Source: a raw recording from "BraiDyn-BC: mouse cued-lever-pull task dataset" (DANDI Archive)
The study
Water-restricted, head-fixed mice were trained over 15 sessions to pull a lever with the right forelimb within 1 s of a tone and hold it for a water drop, while the dorsal cortex was imaged. The collection links cortex-wide activity to behaviour during learning; the same mice were also imaged at rest and under anaesthesia with sensory stimuli.

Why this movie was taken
It is one unselected excerpt of training day 9 (50 of 280 trials rewarded) from an awake female VGluT1-Cre::Ai162 mouse, 140 days old. GCaMP6s in excitatory neurons reports population calcium, not single cells, through the intact skull. Left panel: blue-excited fluorescence. Right panel: blue minus violet dF/F, relative to each pixel's 25th percentile in the clip (black -8.0%, white +30.7%); some blood-flow signal remains on vessels. Olfactory bulbs at top, visual cortex at bottom, left hemisphere on the left. 199 frames, 0 to 59.4 s, nine raw frames averaged per frame (about 0.3 s). Tones (0.2 s): 3.8 s (pull too short), then 8.0, 12.7, 17.5, 22.1, 27.0, 31.7, 36.0, 40.9, 45.6, 50.3, 54.4, 59.4 s (all missed). Lever pull logged at 4.8 s; no water or licks. No scale recorded.

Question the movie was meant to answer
How does activity across the dorsal cortex vary over time, and does it relate to tones, the lever pull or body movement?

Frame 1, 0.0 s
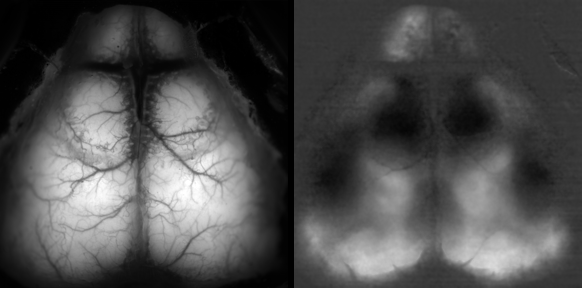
The dorsal cortex of an awake, head-fixed mouse is being viewed through the intact skull, with GCaMP6s reporting calcium summed over many VGluT1-lineage excitatory neurons and their processes. Spikes and synaptic input raise calcium, and the slow sensor smears brief bursts over hundreds of milliseconds. Thalamic input, long-range corticocortical links and callosal axons join sensory, motor and association areas into networks, while arousal and movement shift their balance. In the lever task, a tone should engage auditory pathways, and a pull should recruit forelimb motor and somatosensory cortex, especially on the left, opposite the working right limb. The clip asks whether such events stand out from ongoing activity.

No tone has yet sounded in this clip, but the cortex is already strongly patterned. Visual cortex is about 21% above its low-activity reference in both hemispheres and a parietal–hindlimb/trunk band about 14%, whereas medial frontal motor cortex and a far-lateral somatosensory domain sit about 5% below theirs. Sensory mapping in this mouse puts the whisker-evoked peak of barrel cortex behind that domain, where calcium is slightly raised, so the low patch is probably snout or secondary somatosensory cortex and says little about whisking. The near mirror symmetry suggests a shared spontaneous or arousal-related state, coordinated through callosal or common subcortical input. A similar posterior pattern follows body movement in a resting recording of this mouse, but the load sensor reads only 0.7 of the session average over these first 2 s, so any driving movement was probably ending. The olfactory bulbs are also raised, the left more so; residual blood-flow signal may contribute.

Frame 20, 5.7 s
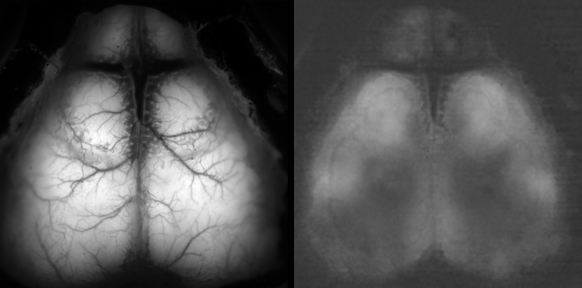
The cortex swaps its dominant network within a few seconds: the posterior visual–parietal state gives way to frontal motor and lateral somatosensory activity. Frontal and lateral calcium first falls further at 0.6–1.2 s, the whole dorsal cortex then rises within about 0.3 s at 1.8 s, and by 3.0 s both anterolateral motor areas and far-lateral patches, probably snout or secondary somatosensory cortex, stand out. This precedes the 3.8 s tone, so it is not tone-evoked; spontaneous facial movement or rising arousal is a likely driver.

Paired parietal or hindlimb–trunk domains are already focal at 3.6 s, around tone onset, and stay raised at 3.9 s, but no distinct auditory focus appears. Most areas are low when the pull is logged at 4.8 s. At 5.4 s the left lateral somatosensory patch and left medial motor cortex rise while their right-hemisphere partners stay low, and by 5.7 s frontal and lateral cortex is strongly active on both sides, with milder midline, probably retrosplenial, elevation. A left lead about 0.6 s after a right-forelimb pull fits contralateral feedback or motor output, but it is a single event, and the bilateral burst resembles the pre-tone pattern. Body movement is below average (0.8), so a small forelimb or facial movement, or arousal, is more likely than a whole-body one.

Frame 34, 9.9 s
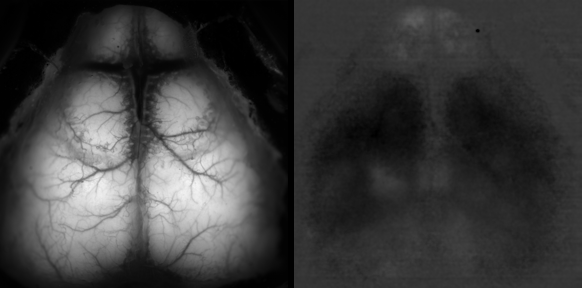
The cortex keeps cycling through network states at a sub-second to second pace, and the missed tone at 8.0 s does not visibly interrupt this. Medial motor activity fades by 6.3 s, with anterolateral motor cortex still moderately raised, as paired hindlimb–trunk or parietal domains and posterolateral visual cortex rise. Anterolateral motor cortex rebounds to nearly 20% at 6.9 s, and by 7.2 s motor and somatosensory areas are active together in both hemispheres. Activity then peaks in left lateral somatosensory cortex, probably whisker or face cortex, at 7.5 s (26%, against 14% on the right) and lingers there at 7.8 s. As this precedes the tone, right-sided whisker or face input is a possible cause, but it is unseen; body movement is slightly above average (1.1) and could contribute.

After the tone, most of the cortex is subdued at 8.4 s, with no clear auditory focus. Anterolateral frontal cortex rises bilaterally at 9.3 s, with no lever pull logged. By 9.9 s, frontal and lateral calcium drops below reference, sparing a left hindlimb–parietal patch. Such a rapid fall suggests a shared pause in excitatory firing. Lowered arousal could cause it, though body movement stays at 1.1, and residual blood-flow signal could deepen it.

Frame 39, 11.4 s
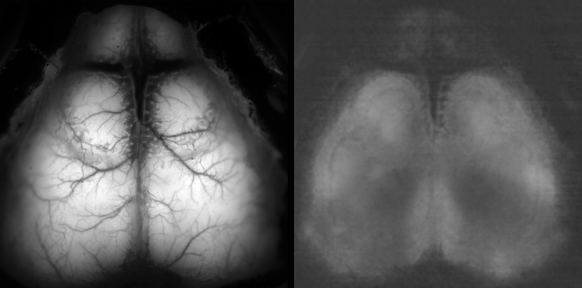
The cortex generates two rounds of coordinated activity with no tone or logged pull and with average body movement (0.9), so this sequence is probably internally driven or linked to small unlogged movement. Medial frontal motor and midline, probably retrosplenial, cortex rise most clearly at 10.2 s. By 10.5 s the rise has spread through somatosensory, parietal and posterior visual areas, strongest in right visual cortex (about 11%), with a left-biased rise in lateral somatosensory cortex (9% against 5%). Anterolateral motor cortex then drops deeply on both sides at 10.8 s, and parietal cortex is low by 11.1 s, while retrosplenial cortex stays relatively raised.

At 11.4 s frontal motor and lateral somatosensory cortex rebound together in both hemispheres within about 0.3 s, leaving the parietal areas between them and the midline less active. This repeats the frontal–lateral pattern seen at 3.0 and 5.7 s, which weakens any pull-specific reading of the bilateral burst at 5.7 s, though not of its brief left lead. Shared thalamic or neuromodulatory drive, perhaps with whisking or facial movement, could synchronise these areas. The small left hindlimb–parietal focus persists through 11.1 s, suggesting a locally sustained input or a residual vascular contribution.

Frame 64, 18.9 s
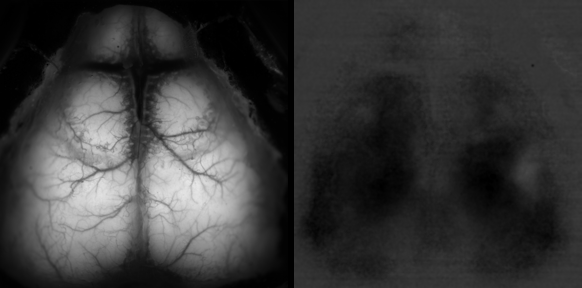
The cortex produces its strongest coordinated event so far between trials, then falls into a widespread low-calcium state. At 12.3–12.6 s, anterolateral motor cortex is active bilaterally (up to 19%) while visual cortex is low. After the 12.7 s tone it dips and recovers by 13.2 s with adjoining face or forelimb cortex; lateral somatosensory cortex is low on both sides at 13.8–14.1 s, and visual cortex is low at 14.4 and 15.0 s.

By 16.5 s, medial frontal motor and far-lateral somatosensory cortex are intensely active in both hemispheres (about 25%), with milder retrosplenial elevation and spared parietal or hindlimb–trunk domains. The lateral focus overlaps the front of this mouse's whisker-evoked zone rather than its peak, so whisking or snout movement is plausible but unseen. In other mice, spontaneous whisking changes firing in a subset of barrel neurons, driven mainly by thalamic and secondary somatosensory input rather than by whisker motor cortex (PMC10860602). Body movement is below average (0.8), so gross movement is an unlikely driver. No pull was logged, and the 17.5 s tone comes later.

Medial motor cortex is already declining at 17.1 s, before the tone. By 17.7 s activity is weaker and more diffuse, without a clear auditory focus. By 18.9 s most areas are below reference, except a right lateral somatosensory patch. Reduced excitatory drive is likely, though delayed blood-volume increase, incompletely corrected, could deepen the fall.

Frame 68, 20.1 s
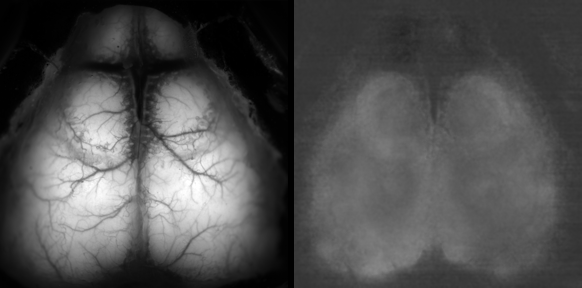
The cortex leaves its low-calcium state through two closely spaced bouts of activity, with no tone or logged pull. Body movement over 18–20 s is among the lowest of the session excerpt (0.5), so ongoing dynamics or a small facial movement are likelier drivers of the first bout than gross movement. Medial frontal motor cortex leads at 19.2 s, with retrosplenial and posterior visual cortex, while the parietal or hindlimb–trunk domains stay low. Lateral somatosensory cortex strengthens by 19.5 s, more on the right, where a patch had stayed raised. This medial-to-lateral order recalls 10.2–10.5 s and probably reflects corticocortical spread or staggered thalamic drive.

Frontal and right somatosensory calcium drops by 19.8 s, sparing retrosplenial and medial visual cortex, perhaps as excitatory firing briefly pauses. By 20.1 s nearly the whole dorsal cortex rises together, including anterolateral motor areas, consistent with a shared arousal or movement signal; body movement is above average (1.2) in the 2 s that begin here. Swings within 0.3 s make slow blood-volume change alone an unlikely cause of the 18.9 s trough, though it could contribute.

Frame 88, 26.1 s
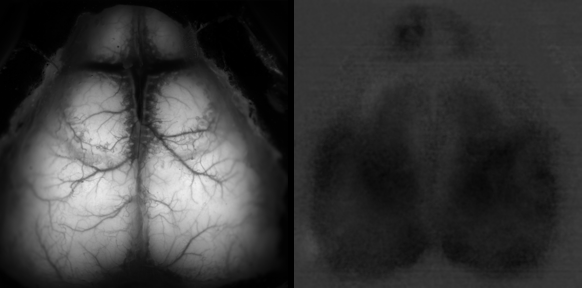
The cortex goes from broad activation to another widespread trough, with frontal and posterior networks alternating in between. Paired hindlimb–trunk domains rise at 20.4 s, and at 21.0 s activity is high in medial frontal motor cortex and peaks in paired far-lateral bands (about 20%). These lie in front of the noise-evoked auditory focus mapped in this mouse, at the lateral edge of its whisker-evoked zone. The event precedes the 22.1 s tone, and body movement is above average over 20–22 s (1.2), so a movement with a whisking or facial component is plausible.

Anterolateral motor cortex drops deeply on both sides at 21.9 s, essentially before the tone, and stays low to 22.5 s while somatosensory–parietal and visual areas remain mildly raised. It rebounds by 23.1 s, after midline and visual areas have bottomed at 22.8 s. The same dip and rebound occurred without a tone at 10.8–11.4 s, so an intrinsic motor-network cycle is likelier than a tone response. Activity shifts to posterolateral somatosensory cortex, stronger on the right, at 24.0 s, then fades; anterolateral motor cortex dips again at 24.6 s and bursts briefly at 25.8 s.

By 26.1 s, before the next tone, posterior and lateral calcium is low in both hemispheres, with the midline and anterior frontal rim relatively spared. As at 18.9 s, shared withdrawal of excitatory drive is probable, perhaps deepened by residual blood-volume signal.

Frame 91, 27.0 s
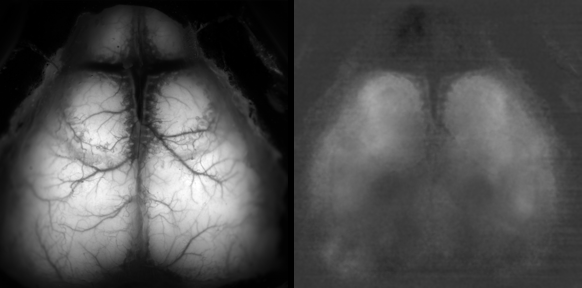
The cortex leaves the trough through a frontal–lateral burst that spreads from medial to lateral within about 0.6 s. At 26.4 s, medial frontal motor cortex and a lateral somatosensory patch rise together in each hemisphere, more strongly on the left, where the rise reaches the whisker-evoked barrel zone, with slight retrosplenial elevation. By 26.7 s the rise fills frontal motor cortex on both sides, and the right lateral area has caught up. At 27.0 s the strongest calcium lies in anterolateral motor cortex (about 15%), while medial motor cortex holds at 8–9% on both sides and the parietal or hindlimb–trunk domains remain comparatively low.

This medial lead recalls 19.2–19.5 s, so staggered thalamic drive or corticocortical spread between motor and lateral somatosensory areas is plausible, perhaps with unseen whisking; body movement is low (0.6). The burst starts before the 27.0 s tone, so the tone cannot have triggered it. Anticipation is possible, but similar bursts occurred well away from tones. No pull is logged.

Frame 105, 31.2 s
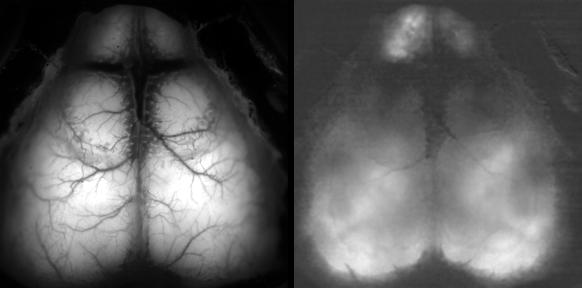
The cortex passes its activity from anterolateral motor areas to a medial motor–whisker network, then to posterior sensory cortex as the mouse moves its body. At 27.6 s, after the tone, anterolateral motor and adjoining face or forelimb cortex intensify on both sides (up to 20%) while medial motor cortex drops. Because this burst began before the tone, the tone could at most have boosted it; unlogged jaw, tongue or forelimb movement is possible, though no lick or pull was recorded. Anterolateral activity outlasts a posterior trough at 28.5 s, then fades.

By 29.7 s the pattern has inverted, with medial motor and lateral somatosensory calcium slightly raised. By 30.6 s activity is strong at this mouse's whisker-evoked barrel peak, 17% on the left and 9% on the right, with medial motor cortex and the olfactory bulbs. Sniffing and whisking are often coupled in rodents, so an exploratory bout is plausible. By 31.2 s activity has moved into parietal, hindlimb–trunk and visual cortex while frontal cortex quietens; the barrel peak stays at 18–19% on both sides. This resembles 0.0 s, including the stronger left bulb. Body movement over 30–32 s is 1.7 times average, the highest of the clip, so reafferent input and movement-linked arousal are likely drivers. The state precedes the 31.7 s tone; blood-flow residue may contribute.

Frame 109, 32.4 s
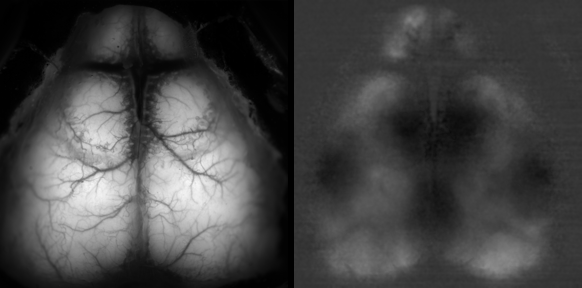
The posterior sensory state collapses as a body-movement bout ends, leaving visual cortex as the main raised area. Visual cortex is at its strongest at 31.5 s (about 29%) while anterolateral motor cortex dips, and medial motor cortex has been fading since 30.9 s, so this opposition begins before the 31.7 s tone. By 32.4 s medial motor cortex, the far-lateral somatosensory domain and retrosplenial cortex are 3–5% below reference, the barrel zone has fallen from about 17% to near 2%, and visual cortex is still at about 10%. The left parietal or hindlimb–trunk focus outlasts its neighbours until 32.1 s, then fades too.

Movement averages 1.7 over 30–32 s and 0.7 over the next 2 s, so loss of reafferent and arousal-linked drive probably explains the posterior collapse. The joint fall of medial motor, far-lateral and retrosplenial areas suggests that a linked network loses excitatory drive together, and its continuation past the tone could include a cue-related component. Anterolateral motor cortex only flickers, to about 6% at 31.8 s, near zero at 32.1 s and 6% again at 32.4 s. Cue-linked preparation is therefore weakly supported, and the anterolateral low around the 22.1 s tone argues against a fixed response. No auditory focus stands out, and no pull or lick is logged.

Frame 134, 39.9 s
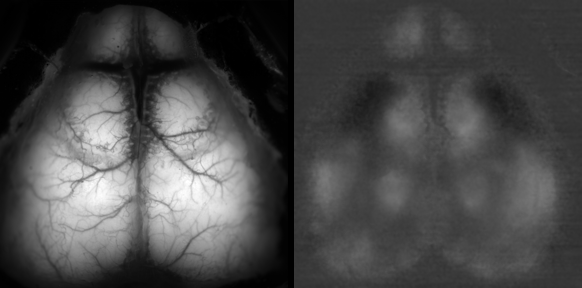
The cortex swings through another deep trough, then alternates between a medial motor–lateral somatosensory pattern and a visual one. At 33.6 s anterolateral motor and lateral somatosensory calcium is profoundly low in both hemispheres while the midline and visual cortex are spared, which suggests a shared but regionally selective loss of excitatory drive. Anterolateral motor cortex has recovered by 34.2–34.8 s, long after the 31.7 s tone. At 35.1 s medial motor and far-lateral somatosensory cortex burst together (about 14%) with no tone or pull.

The 36.0 s tone is followed within 0.6 s by a broad rise at 36.3 s that concentrates in visual cortex at 36.6 s (about 19%). Anterolateral motor cortex then falls to the lowest measurable level by 37.2 s, and visual cortex peaks again at 37.5–37.8 s (about 22%). No visual stimulus is logged and body movement is near average (0.8), so a tone-triggered arousal or eye-movement signal is possible, but the earlier tones did not consistently give a visual rise. After fading at 38.7 s, activity recovers and medial motor cortex peaks at 39.6 s (13%). By 39.9 s anterolateral cortex is low while medial motor, lateral somatosensory (broader on the right) and paired hindlimb–parietal domains are raised. Whisking or postural movement is plausible, but no pull is logged and the next tone has not sounded.

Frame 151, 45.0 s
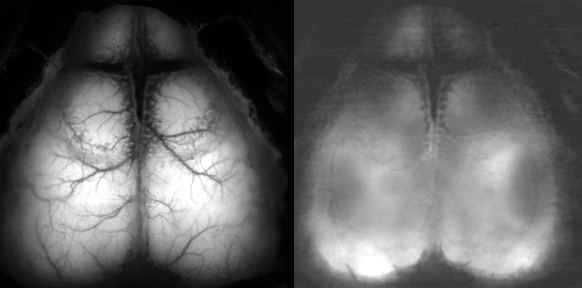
The cortex sweeps its activity from front to back and ends in a very strong posterior sensory state. Frontal and lateral cortex is broadly active around 40.8 s, too close to the 40.9 s tone for slow GCaMP6s to make a tone response likely. Anterolateral motor cortex dips at 41.4 s, and by 41.7 s posterior and retrosplenial calcium is low while frontal cortex is mildly raised.

Medial frontal motor cortex leads the recovery at 42.6 s, and by 43.2 s strong activity fills frontal motor and anterior somatosensory cortex while visual cortex sinks. The gradient dissolves by 44.1 s and reverses by 45.0 s: visual cortex is intensely active (about 30%), more so on the left, with parietal and hindlimb–trunk somatosensory cortex, while anterolateral motor cortex quietens.

Such sweeps probably reflect corticocortical spread or staggered thalamic drive, but body movement also rises from 0.5 over 42–44 s to 1.3 over 44–46 s, so movement feedback and arousal probably build the posterior state, as at 31.2 s. The far-lateral somatosensory domains remain comparatively low, but the whisker-evoked barrel zone behind them is at 12–14%, so whisking cannot be excluded. The 45.6 s tone has not sounded and no pull is logged; visible vessels suggest some blood-flow residue.

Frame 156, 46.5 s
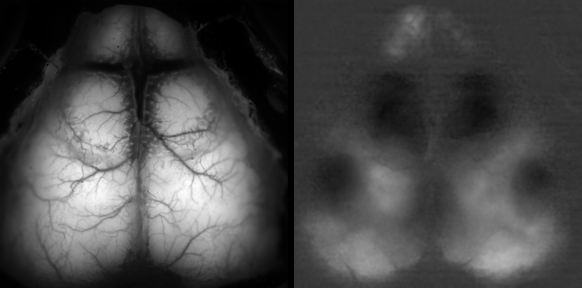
The cortex holds its posterior sensory state for about a second, then lets it fade while motor, far-lateral somatosensory and retrosplenial areas withdraw. Visual cortex peaks at 30% or more in both hemispheres at 45.3–45.9 s with parietal and hindlimb–trunk cortex. Medial and anterolateral motor cortex are already declining at 45.3 s, so the 45.6 s tone did not start this opposition. Medial motor cortex falls below reference by 46.2 s, as the far-lateral domains deepen and retrosplenial cortex sinks; by 46.5 s visual and parietal calcium is also fading, probably as firing falls and GCaMP6s slowly decays.

The joint fall of medial motor, far-lateral and retrosplenial areas repeats 31.5–32.4 s; hindlimb–trunk domains linger on both sides, as a tighter focus on the left. Anterolateral cortex stays low throughout, further weakening the idea of fixed cue preparation. Body movement is again above average (1.3 over 44–46 s, 1.2 over 46–48 s), supporting movement feedback and arousal as drivers of this state. The left olfactory bulb brightens through 45.9 s (17%, against 6% on the right), and the whisker-evoked barrel zone reaches 17–18% at 45.6 s, so sniffing with whisking is compatible but unseen. No auditory focus or pull accompanies the tone.

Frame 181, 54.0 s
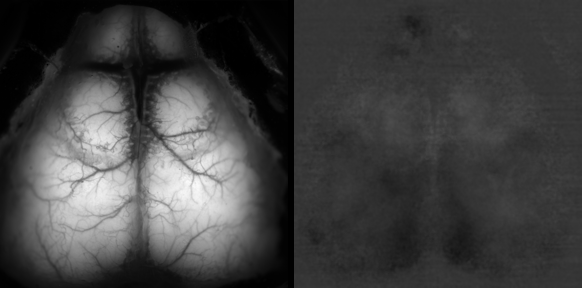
The cortex reverses from the posterior sensory state into the medial motor–lateral somatosensory pattern, then settles into one of its flatter states. Anterolateral motor and lateral cortex falls to the lowest measurable level by 47.4 s. At 47.7 s medial motor cortex has recovered while anterolateral motor cortex is still low, so these motor areas can be driven separately. Medial motor and far-lateral somatosensory calcium peaks at 48.6 s (about 15% and, on the left, 14%) with no tone. After a pause with low visual and retrosplenial activity, the pattern returns by 50.1–50.4 s, more focal on the left.

The 50.3 s tone is too recent for slow GCaMP6s to have caused that rise; unseen whisking or arousal is plausible, while body movement is below average (0.7). After the tone medial motor calcium falls from 15% to below reference by 51.3 s, a post-tone loss also seen after several earlier tones. Visual cortex rises alone to about 16% at 52.2 s, a weak medial motor and lateral rebound follows at 52.8 s, and anterolateral, retrosplenial and visual areas fall below reference at 53.4–53.7 s. By 54.0 s contrast between areas is slight, probably because shared drive has waned. The left olfactory bulb is slightly low at 50.4 s, unlike at 30.6 s, so the bulb does not follow this network. No pull is logged.

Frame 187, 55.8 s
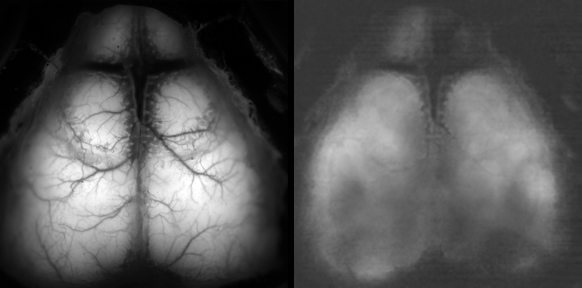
The cortex breaks out of its flat state into an anterolateral motor–somatosensory burst whose timing makes it one of the better candidates for a cue-linked response. Weak lateral somatosensory patches, more focal on the left, appear around 54.3 s, too near the 54.4 s tone to assign to it. Anterolateral motor cortex rises on both sides by 54.6 s, and by 54.9 s it is strongly active (about 17%) with lateral somatosensory cortex, peaking at about 23% in a left focus that is probably face or forelimb cortex. Medial motor cortex rises only to about 8%, retrosplenial and visual areas stay low, visual cortex most at 55.2 s.

The left focus fits a right-sided forelimb or orofacial movement, perhaps too small to log as a pull; body movement is below average (0.7), which argues against a whole-body movement. Similar bursts without tones leave spontaneous movement or arousal possible. Unlike most earlier tones, this one is followed by a rise in medial motor cortex. Activity then reaches parietal cortex by 55.5 s, while the far-lateral domains dip, and becomes widespread by 55.8 s. The right far-lateral band that strengthens then lies in front of the mapped auditory focus, where signal is only about 5%, so it is probably somatosensory and no simple auditory response is seen.

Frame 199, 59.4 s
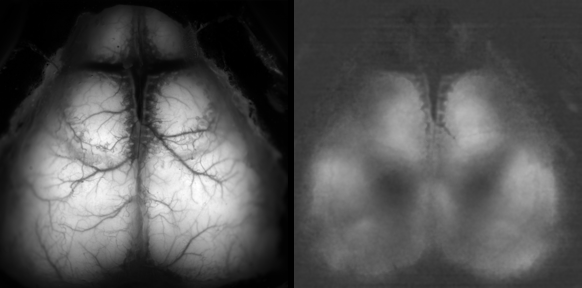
The cortex hands its activity from an anterolateral motor–somatosensory network to the medial motor–lateral somatosensory–retrosplenial network over about 3 s. Parietal or hindlimb–trunk calcium collapses first, by 56.1–56.4 s. Anterolateral motor and adjoining face or forelimb cortex then peaks bilaterally at 56.7–57.0 s (about 18–20%), while medial motor cortex is only moderately raised (7–9%). Medial motor cortex exceeds 10% by 57.6 s as the parietal or hindlimb–trunk domains sink below reference. Far-lateral somatosensory activity strengthens by 58.5–58.8 s, first on the right, with slight retrosplenial elevation; by 59.4 s both sides and posterolateral visual cortex have joined, while anterolateral cortex quietens.

Unseen orofacial movement followed by whisking could explain this order, as could intrinsic network switching. Body movement is low (0.5–0.6), so gross movement is unlikely to drive it. The olfactory bulbs dip slightly at 56.4–57.0 s, the left to about −4%, offering no support for sniffing.

The build-up precedes the 59.4 s tone. Across the clip, the posterior state tracks body movement, while medial motor and far-lateral calcium fell after most tones, to near reference within about 1 s. Tones did not evoke a consistent burst, and one logged pull leaves the link to lever movement unresolved.

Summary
In the dorsal cortex, excitatory neurons linked by callosal, corticocortical and thalamic pathways rise and fall together as networks; GCaMP6s reports their summed, slowed calcium. Three patterns recurred, mostly near-symmetric across the hemispheres. A posterior sensory state joined visual, parietal and hindlimb–trunk somatosensory cortex, with the whisker-evoked barrel zone in its stronger episodes (0.0, 31.2, 45.0 s). A medial motor–far-lateral somatosensory–retrosplenial state appeared at 16.5, 35.1, 48.6 and 59.4 s; its lateral focus lies at the front of this mouse's whisker-evoked zone, so snout or whisker movement is possible but unseen. An anterolateral motor–somatosensory state appeared at 12.3, 27.6, 54.9 and 57.0 s.

Between them the cortex fell into widespread troughs (18.9, 26.1 s) or deep frontal–lateral ones (33.6, 47.4 s), probably through shared withdrawal of excitatory drive, with some blood-flow contribution. Recovery often began in medial motor cortex and reached lateral cortex within about 0.6 s (19.2–19.5, 26.4–27.0 s). Activity swept from front to back at 42.6–45.0 s. Near 54.0 s cortical areas differed little. Transitions took from about 0.3 s to a few seconds, with or without tones.

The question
Partly. Cortical activity varies strongly and in organised, mostly bilateral networks (0.0, 18.9, 31.2, 45.0, 59.4 s). Body movement is the clearest correlate. In 2 s bins the load sensor follows hindlimb–trunk calcium closely (r about 0.8) and visual cortex less (about 0.6), but not medial motor cortex (about 0). The largest movements (30–32 and 44–48 s) coincide with the posterior states, and a resting recording of the same mouse shows the same map. The visual link rests mainly on those two bouts.

Tones evoke no distinct auditory focus and no consistent burst: strong events precede them (3.0, 16.5, 26.4 s), and the anterolateral dip at 21.9 s began before its tone. However, after 11 of 12 tones medial motor calcium fell, on average by about 7%, to near reference within 0.6–1.5 s, with similar falls in far-lateral somatosensory cortex and smaller ones in retrosplenial cortex. The low post-tone level is beyond chance timing. The size of the fall depends partly on the 17.5 s tone meeting a burst, some falls had begun before the tone, and another mouse did not show the effect. It could reflect cue-linked suppression or pausing of ongoing facial movement. The 54.6–54.9 s burst is the exception. The single logged pull (4.8 s) was followed by a brief left-sided lead at 5.4 s, then bilateral frontal–lateral activity at 5.7 s resembling 3.0 s, so a pull-specific signal is suggested but not established.

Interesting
1. Anterolateral and medial motor cortex part company for moments (10.8, 27.6, 47.7 s), although over the whole clip they rise and fall together (r about 0.5). A more consistent opposition, once the shared signal is removed, is between medial motor and visual cortex (about −0.75). Different actions, such as licking versus whisking or body movement, or competition through shared thalamic or inhibitory circuits could explain this. Align many sessions to face and paw video, then silence each area optogenetically.

2. The left olfactory bulb brightens more than the right during posterior states (0.0, 31.2 s; strongest at 45.9 s) and follows body movement, as it does at rest in this mouse. Sniffing, unequal nasal airflow or bulb input to a brain-wide state could explain it, as could residual blood flow or uneven optics. Confidence in the cause is low. Record respiration, block one nostril, and compare the violet channel.

3. A right lateral somatosensory patch stays raised in the 18.9 s trough, then its region strengthens by 19.5 s. Persistent left whisker or face input, or local recurrent activity, could hold it up. It is clearly visible, but one instance makes its role uncertain. Film both whisker pads and test whether trimming the left whiskers abolishes it.

